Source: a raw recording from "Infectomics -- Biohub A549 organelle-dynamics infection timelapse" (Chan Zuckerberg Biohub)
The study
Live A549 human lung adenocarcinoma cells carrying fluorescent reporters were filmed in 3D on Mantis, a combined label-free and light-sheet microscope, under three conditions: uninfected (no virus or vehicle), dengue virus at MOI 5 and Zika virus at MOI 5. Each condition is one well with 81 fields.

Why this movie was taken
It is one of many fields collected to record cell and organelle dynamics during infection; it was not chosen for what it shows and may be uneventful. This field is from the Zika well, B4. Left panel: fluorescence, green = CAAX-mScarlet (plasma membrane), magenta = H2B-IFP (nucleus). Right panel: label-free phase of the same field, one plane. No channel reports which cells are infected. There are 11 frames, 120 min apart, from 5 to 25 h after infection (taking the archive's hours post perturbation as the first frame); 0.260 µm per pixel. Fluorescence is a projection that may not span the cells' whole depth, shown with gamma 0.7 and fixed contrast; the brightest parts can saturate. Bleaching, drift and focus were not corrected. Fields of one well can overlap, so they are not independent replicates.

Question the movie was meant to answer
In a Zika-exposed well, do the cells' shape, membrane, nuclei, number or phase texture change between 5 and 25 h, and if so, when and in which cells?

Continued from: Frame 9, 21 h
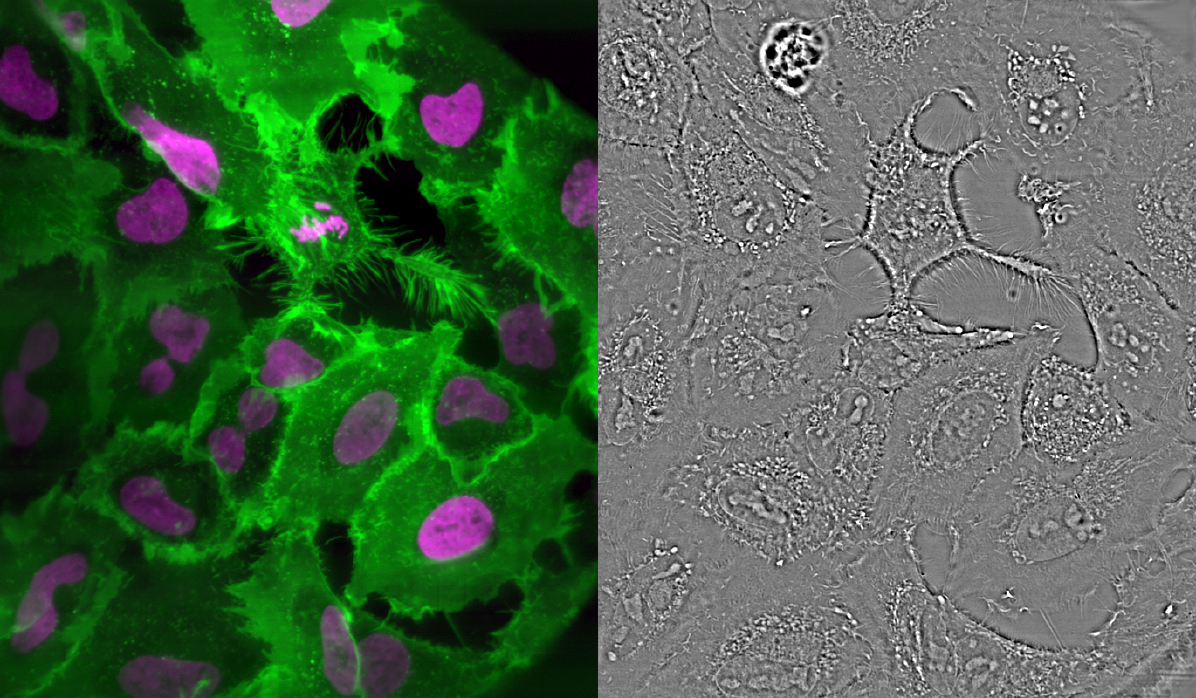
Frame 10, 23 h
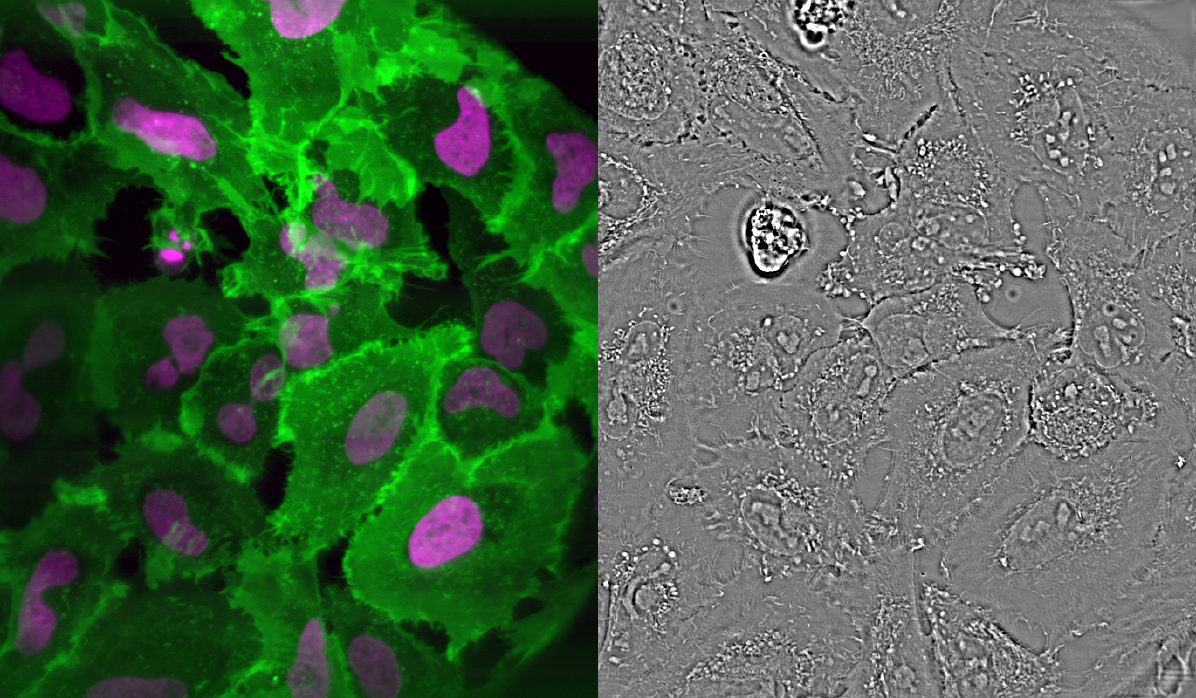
The central cell has left mitosis and is re-spreading: its condensed bar is gone, replaced by two irregular, lobed masses of decondensed H2B. Together they carry about as much H2B signal as its single nucleus at 19 h, as expected when one replicated nucleus is shared out. These are probably two daughter nuclei, though without a clear border a binucleate cell from failed cytokinesis remains possible. Chromosomes unaligned at 21 h could have formed separate lobes. A tiny H2B body beside the nucleus below may be a micronucleus; its origin is unclear.

To the left, a small refractile cell with one very bright H2B mass and several fragments now sits in a new gap, tethered by membrane strands. This is the clearest candidate for apoptosis so far. It is probably the cell that carried the heart-shaped nucleus at 13 h and was still spread with a smooth nucleus at 21 h, so its collapse took less than two hours. A nucleus new at the left edge could be that cell having crawled away, leaving a settled corpse here, but its cytoplasm has more CAAX. Neither case identifies Zika.

Elsewhere, spreading has closed most lower-right gaps, and the upper-right nucleus has bent into a deep bean with smooth H2B around a granular patch. Any damage remains confined to single cells.

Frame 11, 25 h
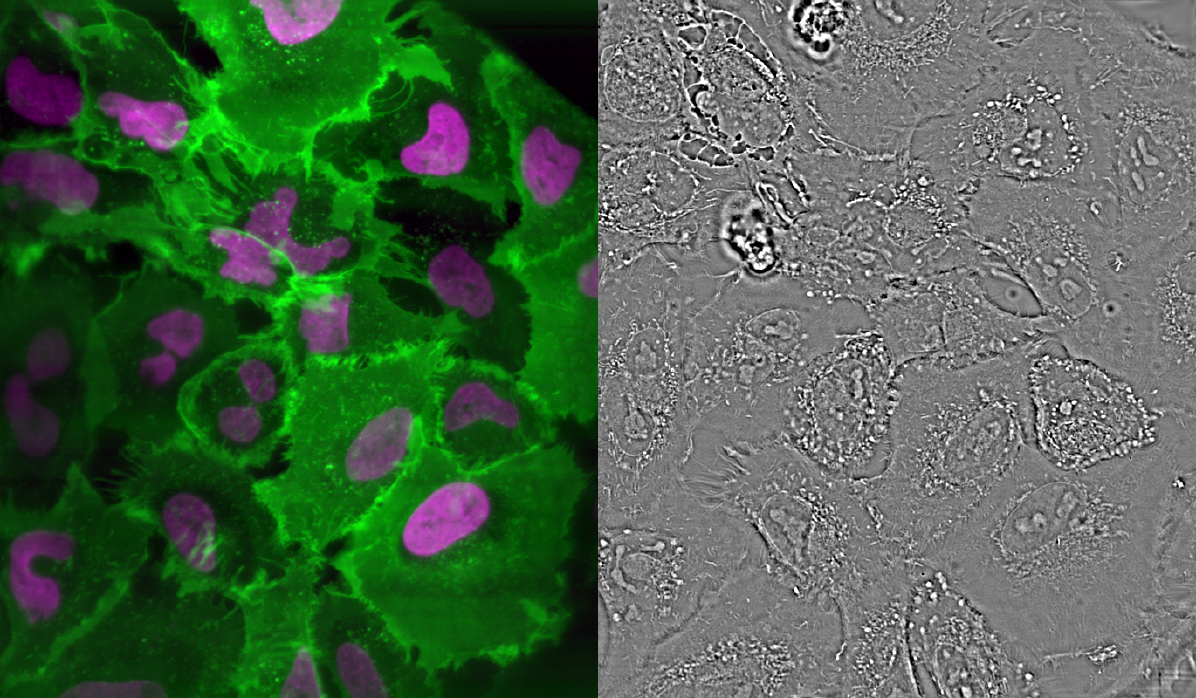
The central cell has probably divided in two: a curved CAAX-rich line now runs between its H2B masses, which favours completed cytokinesis over a binucleate cell, although an overlapping neighbour's edge could look similar. Both nuclei remain deeply lobed, one bent around a cluster of CAAX puncta, probably endosomes near the centrosome. Uneven segregation or mechanical squeezing could explain those shapes.

At left, the refractile corpse has shifted and shrunk, its H2B fragments are no longer visible, and neighbours have filled most of its gap. A cell at right has moved about 16 µm up and inward.

Several scattered cells are now compact, with granular, beaded rims in phase. One, below the daughters, appears to hold two round nuclei of about 80 µm² each. They are the halves of one daughter nucleus that narrowed to a dumb-bell at 19 h and has now pinched apart: their summed area matches it, so this is constriction, not a second nucleus from failed cytokinesis. The compact cell at right and the upper-right cell hold bent nuclei around round granular zones. Zika viroplasms shape nuclei this way by 24 h in other cells (PMC8699624), so infection is plausible for them but unproven; crowding could also contribute. At upper left, dark-edged clear compartments ring one cell, either gaps between tethers or peripheral vacuoles. By 25 h this field shows division, motility and isolated death, without synchronous damage; infection remains unassignable.

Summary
These A549 cells keep their sheet together by crawling, adhering and dividing. The 5 h population is spread, attached and gapped. By 11 h lamellae have joined the lower cells, and by 15–17 h most remaining gaps have narrowed. Later gaps open when cells contract, divide or move away.

A cell in prometaphase at 5 h has two daughters by 7 h, and another division probably occurred by 9 h. At 15 h paired, condensed H2B masses in rounded cells show a late division, and both presumed daughters have re-spread by 17 h; a neighbour probably divided between 13 and 15 h too. The central cell is in mitosis at 21 h and has apparently divided by 25 h. Mitotic cells draw in while retraction fibres hold their old attachments.

Death appears limited: a refractile clump at 15 h, whose origin is uncertain, and a probable apoptotic cell at 23 h that had looked healthy at 21 h. Visible nuclei rise from roughly 15 to the low twenties, through division and cells entering the field. By 25 h several cells are compact and granular, but most remain attached and spread.

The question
The movie answers partly. Cell shape, contacts and visible nuclear number change from 5 to 25 h (compare 5, 11 and 25 h), mostly through migration and division. Constricted or bent nuclei become conspicuous at 17–25 h, and compact, granular cells from 15 h, in scattered cells without a shared onset. CAAX shows changing edges and puncta, but no population-wide loss.

Comparison fields sharpen this. Notched outlines among whole nuclei rise here from 9 of 64 (5–13 h) to 26 of 57 (19–25 h). Three uninfected fields go from 17 of 173 to 27 of 178; two other Zika fields rise from 3 of 35 to 18 of 52 and from 5 of 62 to 5 of 35. These counts repeat the same cells over time and include some touching nuclei, so they suggest a Zika-well tendency without proving one. Phase texture coarsens in the uninfected fields too, so overall granularity is not evidence of infection. At 25 h, dark-edged clear compartments surround one upper-left cell; they are probably gaps between tethers, though peripheral vacuoles cannot be excluded. Without an infection marker, and with one well per condition, no cell's change can be attributed to Zika.

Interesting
1. Some nuclei bend around a round, granular zone, most clearly in the compact cell at right, followed in every frame from 15 to 25 h, and at upper right by 21–25 h. In astrocytoma cells Zika gathers the ER into a compact viroplasm beside a bean-shaped nucleus, in 79% of infected cells at 24 h (PMC8699624). Confidence is high for the shapes and low to moderate for a viroplasm, because centrosomal organelles or crowding could do the same. An ER label, Zika-envelope and double-stranded RNA staining and 3D stacks would test it.

2. One daughter nucleus from the 15 h division narrows to a dumb-bell by 19 h and lies as two 80 µm² halves at 25 h, with no sign of mitosis and no gain in area. Confidence is high that this is constriction of one nucleus rather than failed cytokinesis, and low for cause. A lamin label and myosin or microtubule inhibition would test it.

3. The central cell has unaligned chromosomes at 21 h and its presumed daughters have lobed nuclei at 23–25 h. A segregation error is possible, with low confidence because anaphase was unsampled and the daughters at 7 h were also lobed before becoming fuller by 9 h. Imaging every 2–5 minutes, with kinetochore labels and an infection reporter, would test it.

